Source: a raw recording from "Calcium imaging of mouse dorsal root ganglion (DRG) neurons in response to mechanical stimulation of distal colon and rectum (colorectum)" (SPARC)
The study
The authors image mouse dorsal root ganglia (DRG, T12 to S1) ex vivo, still connected to the colorectum, to characterize how colorectal afferents respond to mechanical and chemical stimuli and where their cell bodies lie.

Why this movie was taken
It is one of many recordings made to catalogue responding neurons, not chosen for what it shows, and may be uneventful. It shows the S1 DRG of mouse 20200901 (saline group); the file name indicates graded colorectal distension (15 to 60 mmHg). VGLUT2 sensory neurons express GCaMP6f (brighter when calcium rises); only a small share serve the colon. Widefield. Left: fluorescence as deposited, reduced in size. Right: same field, aligned, each spot's rise over its baseline relative to its surroundings (black none, white 6%), lightly smoothed in space and time; it hides field-wide changes, and focus shifts, movement or debris can light it up. Rings or crescents there when tissue shifts are probably dust. 175 frames, one in 7 of 1225, so brief events may be missed. No time stamps (complete recordings last about 30 to 35 s); stimulus onsets and scale not recorded.

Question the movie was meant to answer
Do any neurons in this ganglion change calcium during colorectal distension, and if so, where and when?

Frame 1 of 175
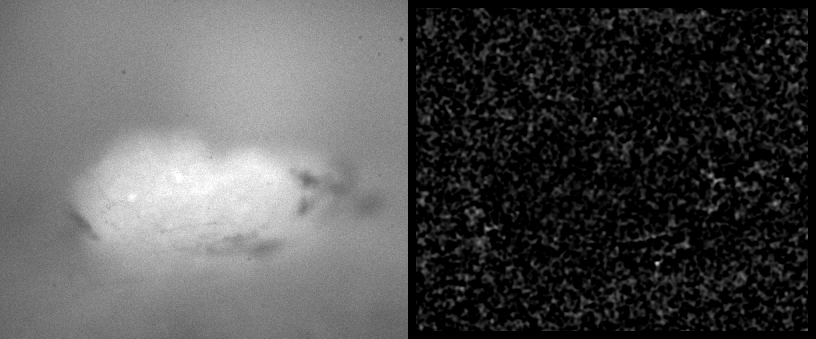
The S1 dorsal root ganglion holds the cell bodies of sensory neurons whose axons split, one branch running to peripheral targets and the other to the spinal cord. A small share reach the colorectum, in S1 mainly through the pelvic nerve. When distension stretches the gut wall, mechanically gated channels depolarise those endings; if spikes reach and invade the soma, voltage-gated calcium channels open and GCaMP6f brightens within a fraction of a second, then fades more slowly as calcium is cleared. Graded pressure could therefore separate low-threshold from high-threshold afferents, with each responder expected to appear as a soma-sized spot.

At this moment the ganglion appears to be at rest. Its glow is the pooled resting GCaMP6f signal and autofluorescence of many packed, out-of-focus neurons, so few somata can be told apart. Two compact bright spots in the ganglion are probably somata with high resting calcium or strong expression, but neither stands out in the rise map, so brightness alone is not activity. That map holds mostly noise; its faint streaks follow the dark strands along the ganglion's margin and end, probably connective tissue or vessels shifting slightly, and the few pinpoints look too small for somata. No neuron is convincingly responding yet, and whether pressure has begun is unknown.

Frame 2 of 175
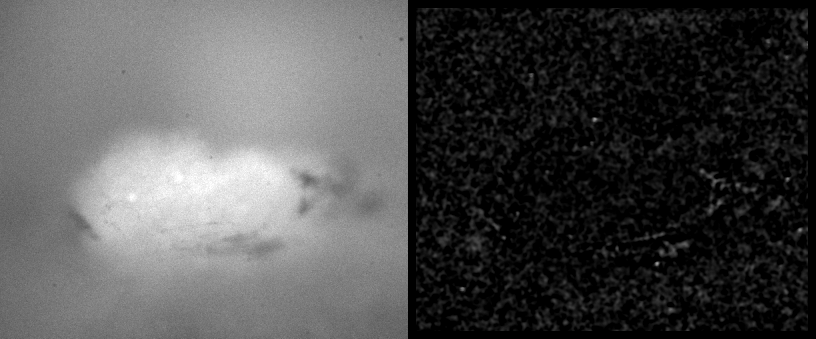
The ganglion stays at rest: no neuron shows a soma-sized calcium rise. The two frames are probably about 0.2 s apart, long enough for GCaMP6f to begin brightening if a soma had fired a burst, so the lack of any new spot suggests that no visible neuron was strongly recruited. A single spike, or firing in deep, blurred cells, could still be missed. The two bright presumed somata keep their glow without rising in the map, which supports reading them as high resting signal rather than activity.

What persists in the map follows anatomy other than cell bodies: thin streaks still trace the dark strands along the ganglion's lower margin and at its end, and a faint line and diffuse haze lie near the strand at the opposite end. This fits connective tissue or vessels sitting slightly off their baseline position or focus. Whether the colon is being distended yet cannot be told.

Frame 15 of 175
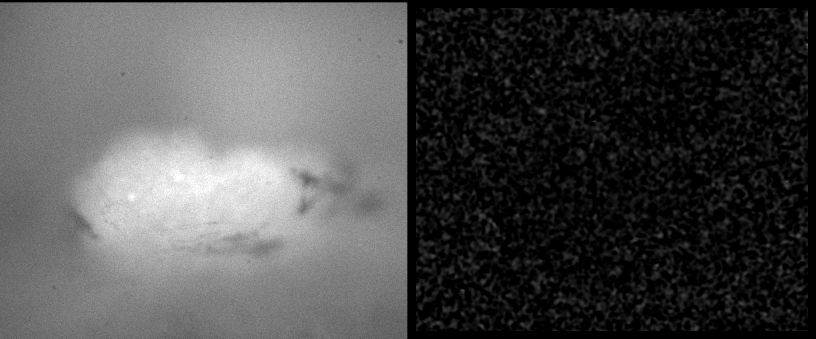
The ganglion's neurons stay quiet over these roughly 2.5 s: no soma-sized calcium rise appears and persists, and the two bright presumed somata hold their glow without rising. GCaMP6f would have had ample time to report a sustained burst, so no resolvable neuron was strongly driven, though sparse spiking or deep cells could escape.

What changed is mechanical. The ganglion holds still for about 1.5 s, then shifts abruptly, within a few tenths of a second, by roughly a third of the width of a bright presumed soma, and stays there. An empty strip opens at the image edge and the dust slides against the ganglion, as expected if the recording was already aligned to the moving tissue. The streaks along the dark strands fade as this happens, so the ganglion has moved away from its starting position rather than settled back. A recording of the same ganglion at another depth shifts at nearly the same point after its start. That favours a movement triggered with the stimulus, perhaps the filling colorectum pulling through the nerve, over slow relaxation. This is therefore a plausible first distension step, although no pressure record confirms it.

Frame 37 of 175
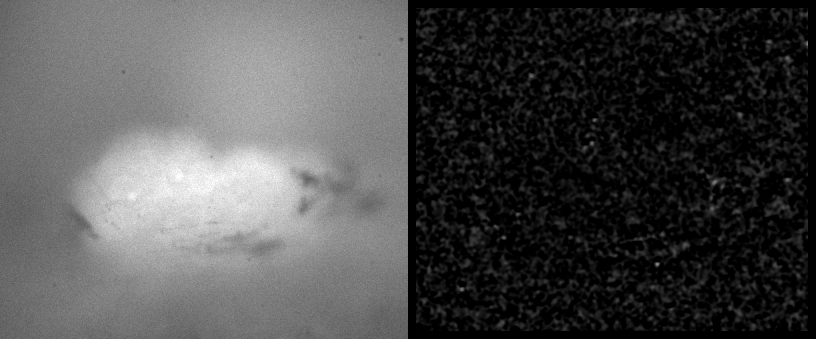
The ganglion's neurons remain quiet for roughly another 4 s: no soma-sized calcium rise appears and holds, and the two bright presumed somata still do not light up in the rise map. GCaMP6f should have reported sustained firing over this time, so no resolvable colorectal afferent was strongly driven; weak or deep responses remain possible.

The tissue, however, completes a full excursion. The ganglion creeps slightly further from its starting place, to just over half the width of a bright presumed soma, then returns within about half a second and stays there to the close. The faint lines along the lower marginal and end strands come back with this return, because the map's baseline mostly reflects the displaced position. The excursion lasted about 4 s in all, close to the 5 s pressure steps used in a very similar mouse colorectum-ganglion preparation (PMC6513768). It could therefore be one distension step, the gut pulling through the nerve while filled and letting go as it emptied. If so, this lowest pressure recruited no visible neuron.

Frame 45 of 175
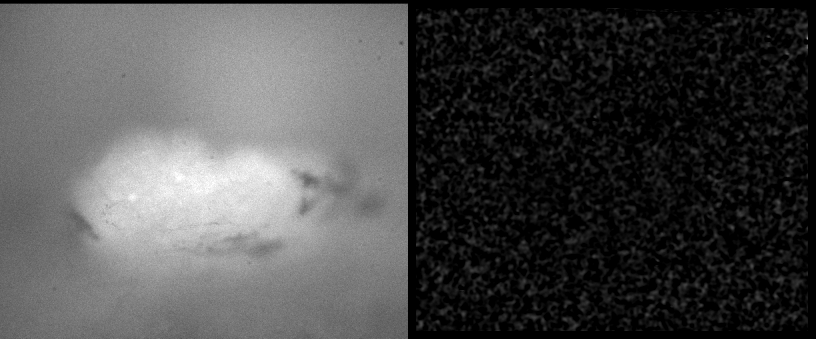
The ganglion's neurons remain quiet through this further 1.5 s or so. No soma-sized calcium rise emerges, and the two bright presumed somata keep glowing without lighting the map, so no resolvable cell shows the sustained firing that a strongly driven colorectal afferent should report.

The ganglion instead leaves its starting position again. After resting there for about half a second, it jumps within one or two sampled frames by more than a third of the width of a bright presumed soma, then creeps on. The strand signal fades with the jump and the empty strip reopens at the image edge, as in the first excursion. A repeat in the same direction after about 6 s argues against slow relaxation and random bath flow, and the other recording of this ganglion moves at the same point. It fits a second pressure step pulling on the attached nerve. Timing is the only evidence for that, since no pressure was recorded. So far the step has not visibly recruited a neuron.

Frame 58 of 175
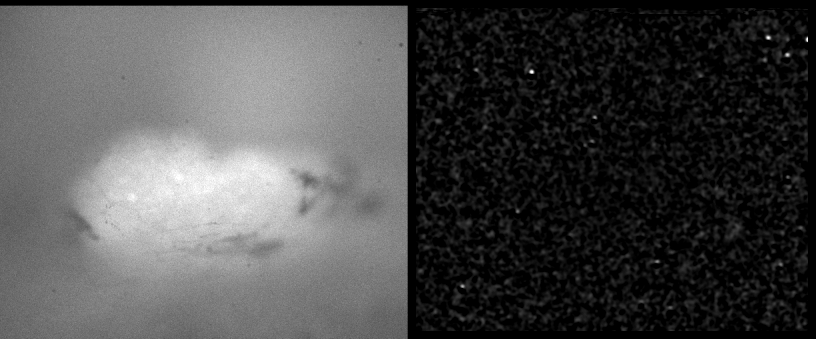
The ganglion's neurons stay quiet for most of another 2.5 s. No soma-sized calcium rise builds and holds within the cell-body mass, and the two bright presumed somata still do not rise in the map. One faint, hazy patch below the end strands, beyond the well-defined mass, begins to emerge only at the close, at under 1% above its surroundings. It is barely above noise, so it cannot yet be called a response.

The ganglion meanwhile stays displaced and creeps further, to about two thirds of the width of a bright presumed soma, already beyond the first excursion. The dust pinpoints brighten and the empty edge strip widens with it, while the strands stay nearly dark, so the tissue moves mostly as one piece. A larger, slowly growing offset is what a higher pressure step would produce as the colorectal wall yields and pulls on the nerve. That makes this a plausible second distension step, still without a clearly recruited neuron.

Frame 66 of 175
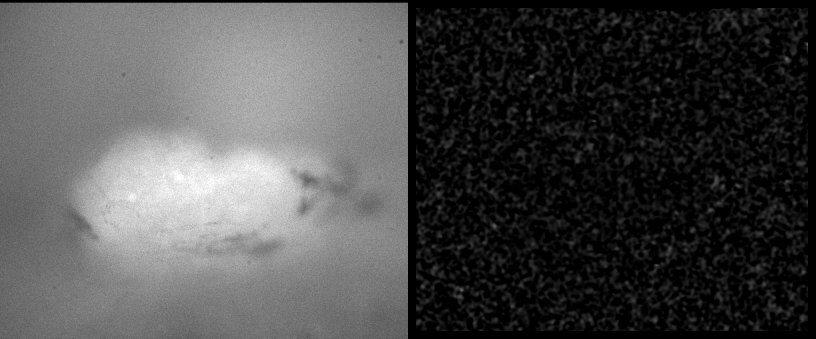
A faint calcium signal may flicker below the end strands while the ganglion is displaced. The hazy patch beyond the cell-body mass peaks at about 1% above its surroundings, then fades within about half a second, before the tissue moves, while the dust pinpoints stay lit. Its timing therefore does not follow the shift, and a brief burst in a deep, blurred neuron could produce it, though the rise is too small to settle. Within the mass, no soma-sized rise holds and the two bright presumed somata stay level.

The ganglion then slides partway back within about 0.2 s, as the pinpoints vanish together and the empty edge strip narrows. This excursion lasted about 4 to 5 s, as long as the first but reaching further. Two held displacements of similar length and rising size suit graded pressure steps better than intermittent tugging or bath flow. If so, the patch flickered late in the second step, but a rise this faint cannot yet be assigned to pressure.

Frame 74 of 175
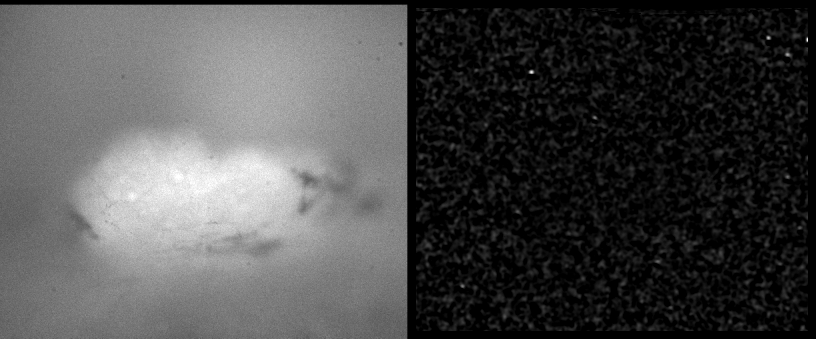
The ganglion's neurons remain quiet for about another 1.5 s. No soma-sized calcium rise appears and holds, and the two presumed bright somata still do not rise, so there is no sign of the sustained firing expected from a strongly driven, resolvable colorectal afferent. The tiny flecks within the ganglion are near noise level and too small for cell bodies.

The ganglion finishes returning and then sets off a third time. It reaches its starting position for about half a second, when the end and lower marginal strands light faintly, then jumps in the same direction as before by more than half the width of a bright presumed soma within about 0.4 s, and the dust pinpoints light. It does not cross to an opposite side: each excursion leaves from and returns toward the same place. The third departure comes about 6 s after the second, the spacing the first two had, and the other recording of this ganglion moves at the same point. A timed series of pressure steps explains that better than tugging or flow.

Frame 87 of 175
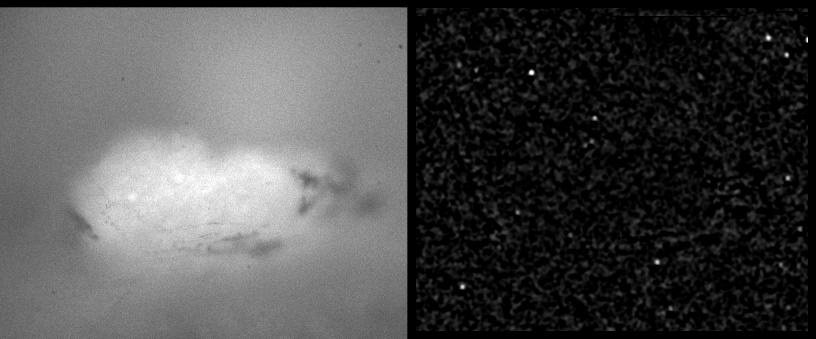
A weak, flickering calcium signal may be starting in one neuron within the cell-body mass, just above the lower marginal strands. A compact, small-soma-sized spot rises two or three times to about 1% above its surroundings, each time for a few tenths of a second, then is lost by the close. The tissue keeps moving the same way as it fades, so displacement explains it poorly, but it is barely above noise. A faint haze also returns below the end strands in the last half second, near 1%. The two bright presumed somata stay level.

The ganglion itself stays displaced and creeps further, almost to the full width of a bright presumed soma, more than in either earlier excursion. The dust pinpoints brighten together and faint streaks return at the strands, hinting at slight stretch or tilt. The growing offset suits a third, higher pressure step pulling on the nerve. If so, sparse firing in one or two afferents could be beginning about 2 s into it.

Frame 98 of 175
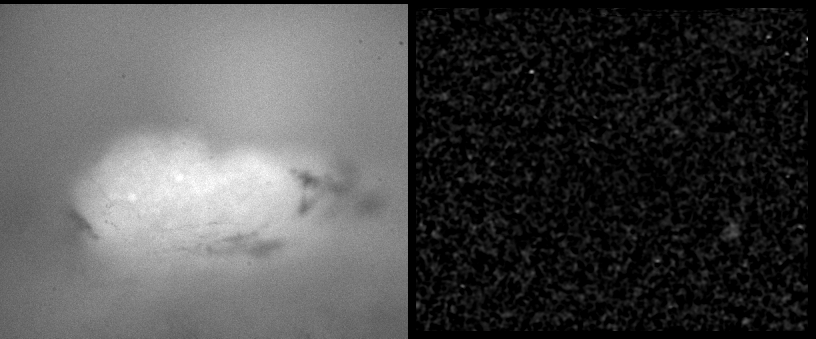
A probable neuron below the end strands, just beyond the clear cell-body mass, raises its calcium while the ganglion is held displaced. Its hazy GCaMP6f signal grows over about 1.5 s from roughly 1% to 2.5% above its surroundings, in the same place as the earlier flicker. The dust pinpoints and the tissue offset barely change meanwhile, so a shift cannot easily account for the growth. The soma probably lies out of focus, since the patch is nearly twice as wide as the bright presumed somata. Slowly building rather than abrupt calcium suggests continued or accelerating firing. Within the resolvable mass no neuron clearly rises.

The ganglion then slides back within about 0.4 s; pinpoints and marginal streaks fade together, and the patch halves but does not vanish. This excursion lasted about as long as the earlier two and reached further, about the width of a bright presumed soma. If the excursions are graded pressure steps, this neuron was driven late in the third. That link rests on movement timing alone.

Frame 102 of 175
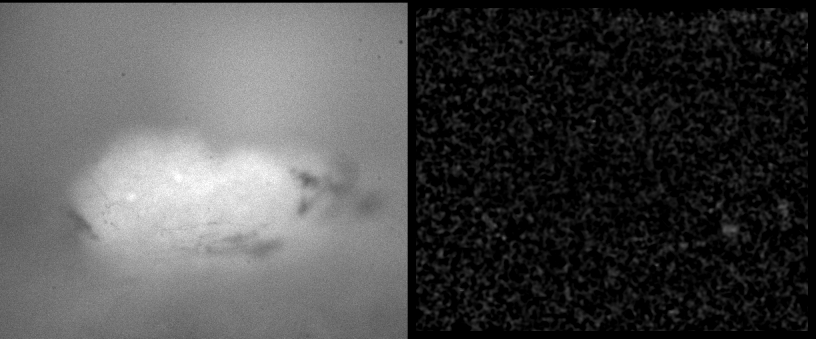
The probable neuron below the end strands keeps its calcium raised after the ganglion has slid back. Its hazy signal holds near 1% above its surroundings for about half a second, then strengthens again to nearly 2% in the same place. Dust and most strands have gone dark by then, so displacement does not explain it. The dimming and recovery fit calcium being cleared and then topped up by renewed firing in an out-of-focus soma. Its outline looks uneven, as expected of so weak a signal in noise.

The ganglion settles rather than swinging past its resting position: the remaining pinpoints fade and the offset stops shrinking, still slightly displaced from where it began. If the last excursion was a pressure step, this activity outlasts it. It could be afterdischarge, a response to pressure remaining in the gut, or spontaneous firing. Small patches near the strands are brief and faint. No neuron in the clear cell-body mass rises.

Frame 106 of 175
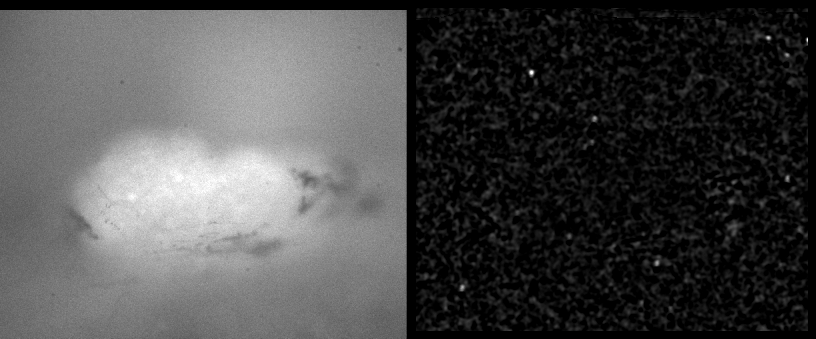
The probable neuron below the end strands is still holding raised calcium, at about 1.5 to 2% above its surroundings for more than half a second. The ganglion is almost still here, and dust and strands are dark, yet the patch is among the strongest signals in the map and keeps its place and width. This is good evidence against displacement: a soft-edged GCaMP6f signal with nothing else lit fits an out-of-focus soma that continues to fire. A local change of focus cannot be fully excluded. No neuron in the clear cell-body mass rises.

The ganglion then makes its largest jump so far, about the full width of a bright presumed soma within one sampled frame, and pinpoints light beside dust again. This is the fourth departure, in the same direction and at the same spacing of about 6 s as the others. It therefore fits the start of a fourth, highest pressure step. The patch dims only slightly across the jump, so the movement itself neither creates nor removes it.

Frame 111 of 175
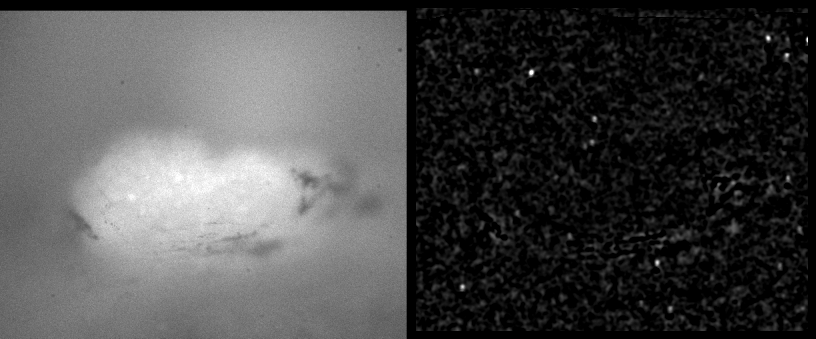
The probable neuron below the end strands keeps its calcium raised through this further second. Its hazy GCaMP6f signal dips briefly to about 1% above its surroundings after the jump, recovers to about 2%, and remains visible at the close. It behaves much as it did when the tissue was nearly still, so the neuron is probably still firing at a modest rate, and the new displacement has not yet driven it harder. The two bright presumed somata do not light up. The spot above the lower marginal strands is only faintly present.

The ganglion holds its largest displacement, well over the width of a bright presumed soma. Fine paired bright and dark streaks sharpen along the lower marginal and end strands, the pattern expected when fixed dark structures are slightly stretched, tilted or refocused. A stronger pull through the nerve, as at the highest pressure step, would do this. The strands show where to be cautious, but the patch lies clear of them.

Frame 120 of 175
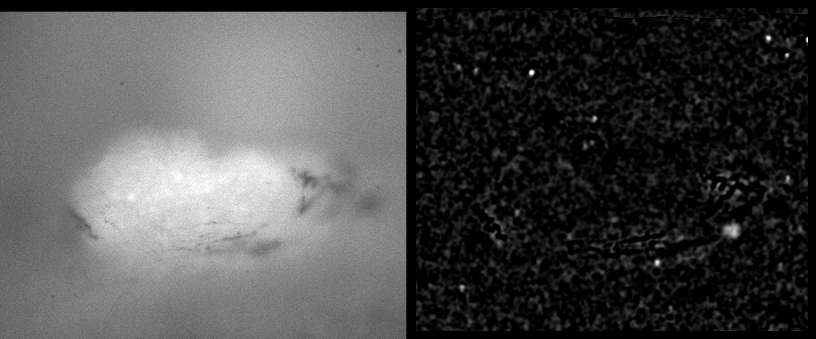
The probable neuron just beyond the clear cell-body mass, below the end strands, now gives its strongest response. Its haze first sinks to about 1% above its surroundings, then climbs to about 4% within roughly 0.6 s as a compact, rounded signal, still strengthening at the close. The tissue is held still in its displaced position throughout, and strands and dust barely change, so displacement explains the rise poorly.

The fast onset fits a spike burst opening voltage-gated calcium channels in the soma, with GCaMP6f reporting the influx. The soma probably lies out of focus, since the signal is soft-edged and nearly twice as wide as the two bright presumed somata, and background glow would dilute its rise. If the present displacement is the highest pressure step, the burst starts over 2 s into it, so it may need sustained stretch or summed input; spontaneous firing remains possible.

A second, small-soma-sized spot within the mass, above the lower marginal strands, also rises to about 1.5% and holds. It sits where the earlier flicker was and is a weaker candidate neuron.

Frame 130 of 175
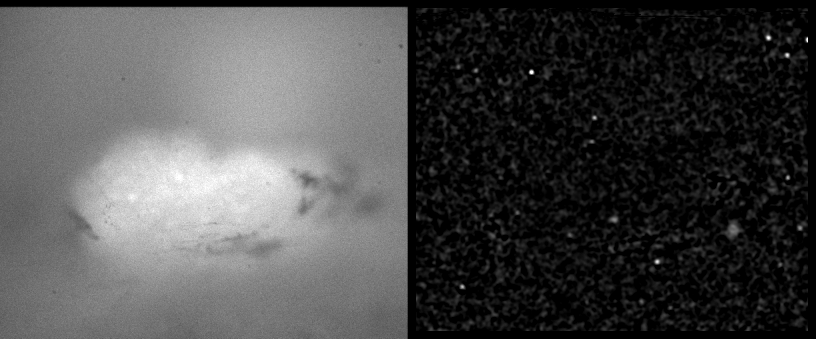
The probable responder below the end strands has peaked and is now partly recovering. Its GCaMP6f signal reaches about 4.5% above its surroundings, drops by half over about a second, rises again slightly for half a second, and is falling at the close. The strands stay lit and the tissue is held still through the peak, the drop and the small second rise, so these are probably calcium: a spike burst, clearance by pumps and buffering, then a further short burst. The last fall begins as the ganglion starts sliding back, ending a displacement of about 4 to 5 s. A stimulus ending then would have the same effect, but some refocusing may contribute.

A second neuron is probably active within the cell-body mass, just above the lower marginal strands. Its compact spot peaks near 2%, dips to about 1% and rises again, while the neighbouring strands hold steady. It matches a small soma in size, so fluctuating calcium explains it better than movement. No other neuron clearly rises.

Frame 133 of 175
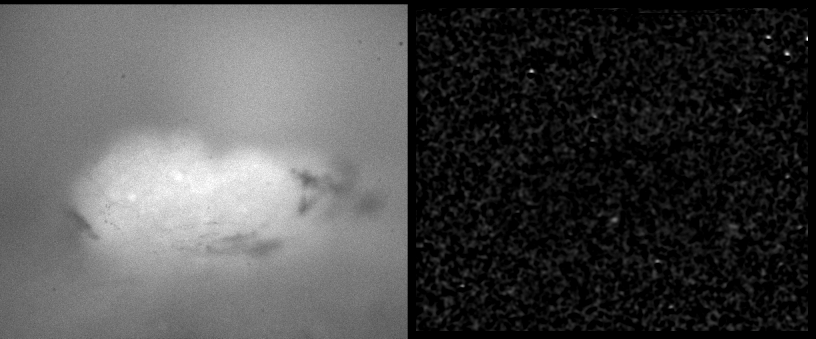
The probable responder below the end strands is losing its calcium signal: over roughly 0.6 s its GCaMP6f glow dims in place from a compact patch to a faint haze about 1% above its surroundings. Calcium being pumped out and buffered after firing stops, or falls to sparse spikes, would produce this. The ganglion is sliding back over the same interval, as the dust pinpoints dim and the empty edge strip narrows. If the displacement marks a pressure step, the neuron is recovering as the gut is released, but refocusing could account for part of the fall.

The second probable neuron, within the cell-body mass above the lower marginal strands, behaves differently. Its spot brightens to about 2.5%, its highest yet, just as the strands and dust fade, then begins to dim. A spot that brightens while displacement signals collapse is hard to attribute to movement, so it is probably a small neuron still firing, or firing again, as the pull is released. Neither signal can be tied to distension with certainty.

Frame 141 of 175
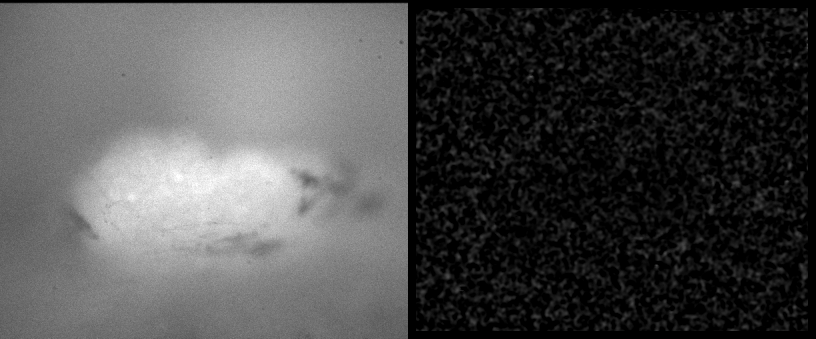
The two probable responders both return to rest. The out-of-focus neuron below the end strands loses its remaining GCaMP6f signal within about half a second and does not brighten again. The smaller cell above the lower marginal strands declines more slowly, from about 1.4% above its surroundings to nothing over roughly a second. A smooth fall of this kind fits calcium being pumped out and buffered once firing stops. Dust pinpoints fade over much the same time, but this spot brightened earlier as they dimmed, so displacement is the poorer explanation.

The ganglion creeps back and comes to rest still about a third of the width of a bright presumed soma from where it began, as a stretched gut and nerve might after release. It holds nearly the same offset it had just before the fourth excursion, when the larger cell was glowing; now that cell is dark, so the earlier signal was not produced by position alone. No other neuron convincingly rises, and the two bright presumed somata remain inactive.

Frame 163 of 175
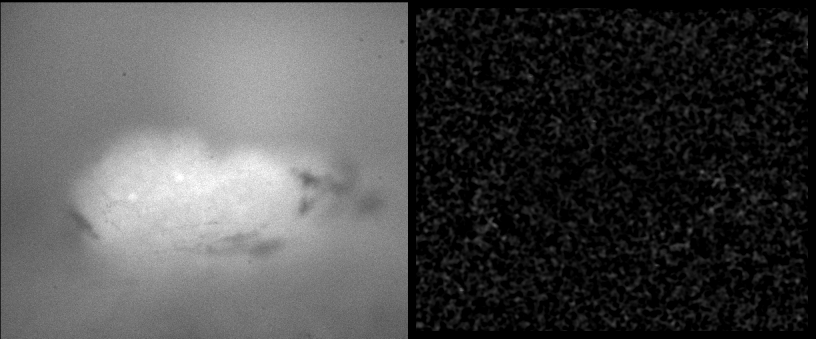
The ganglion's neurons stay quiet for roughly another 4 s. Neither the probable responder below the end strands nor the smaller one above the lower marginal strands produces another calcium rise, so their earlier activity was an episode rather than tonic firing. The ganglion also stays put, without the abrupt, held excursions that came about every 6 s before. Cells falling silent when the pulling stops is what one would expect if the excursions were pressure steps and the series is over, although a spontaneous burst that happened to end would look the same. The two bright presumed somata still glow without rising, and no other cell shows a soma-sized signal that holds.

The tissue makes only small movements near its resting position. Faint flecks come and go at the strands of both ends, weakly and without a steady outline, and the lower tip of the end strands lights briefly in the same way. Because they follow the strands, slight stretch, tilt or noise explains them better than calcium in any one neuron.

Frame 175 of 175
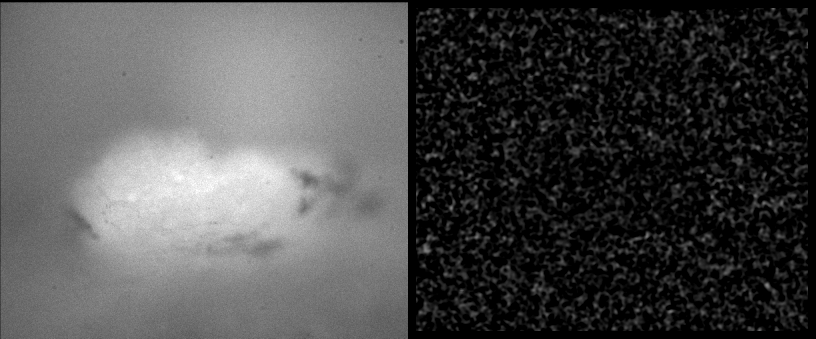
The ganglion's neurons end the recording quiet: over these last 2 s or so, no cell shows a soma-sized calcium rise that builds and holds. Faint flecks recur at the strands of both ends without a steady outline, as expected from slight residual tissue movement, and neither probable responder reactivates. The rise map brightens in the final frame both inside and outside the ganglion, so this is noise, probably from less smoothing at the end of the record, not recruitment of neurons. The two bright presumed somata keep their glow to within about 1%, so their calcium does not detectably change.

Overall, two probable neurons showed calcium episodes: an out-of-focus one beyond the clear cell-body mass, strongest about two-thirds of the way through, and a weaker, smaller one within the mass. Both were most active during or just after the largest of four held, growing displacements of the ganglion, which probably mark the distension steps. Without a pressure record, neither can be confirmed as a colorectal afferent or given a threshold. Silence elsewhere fits sparse colonic innervation but does not exclude weak or deep responses.

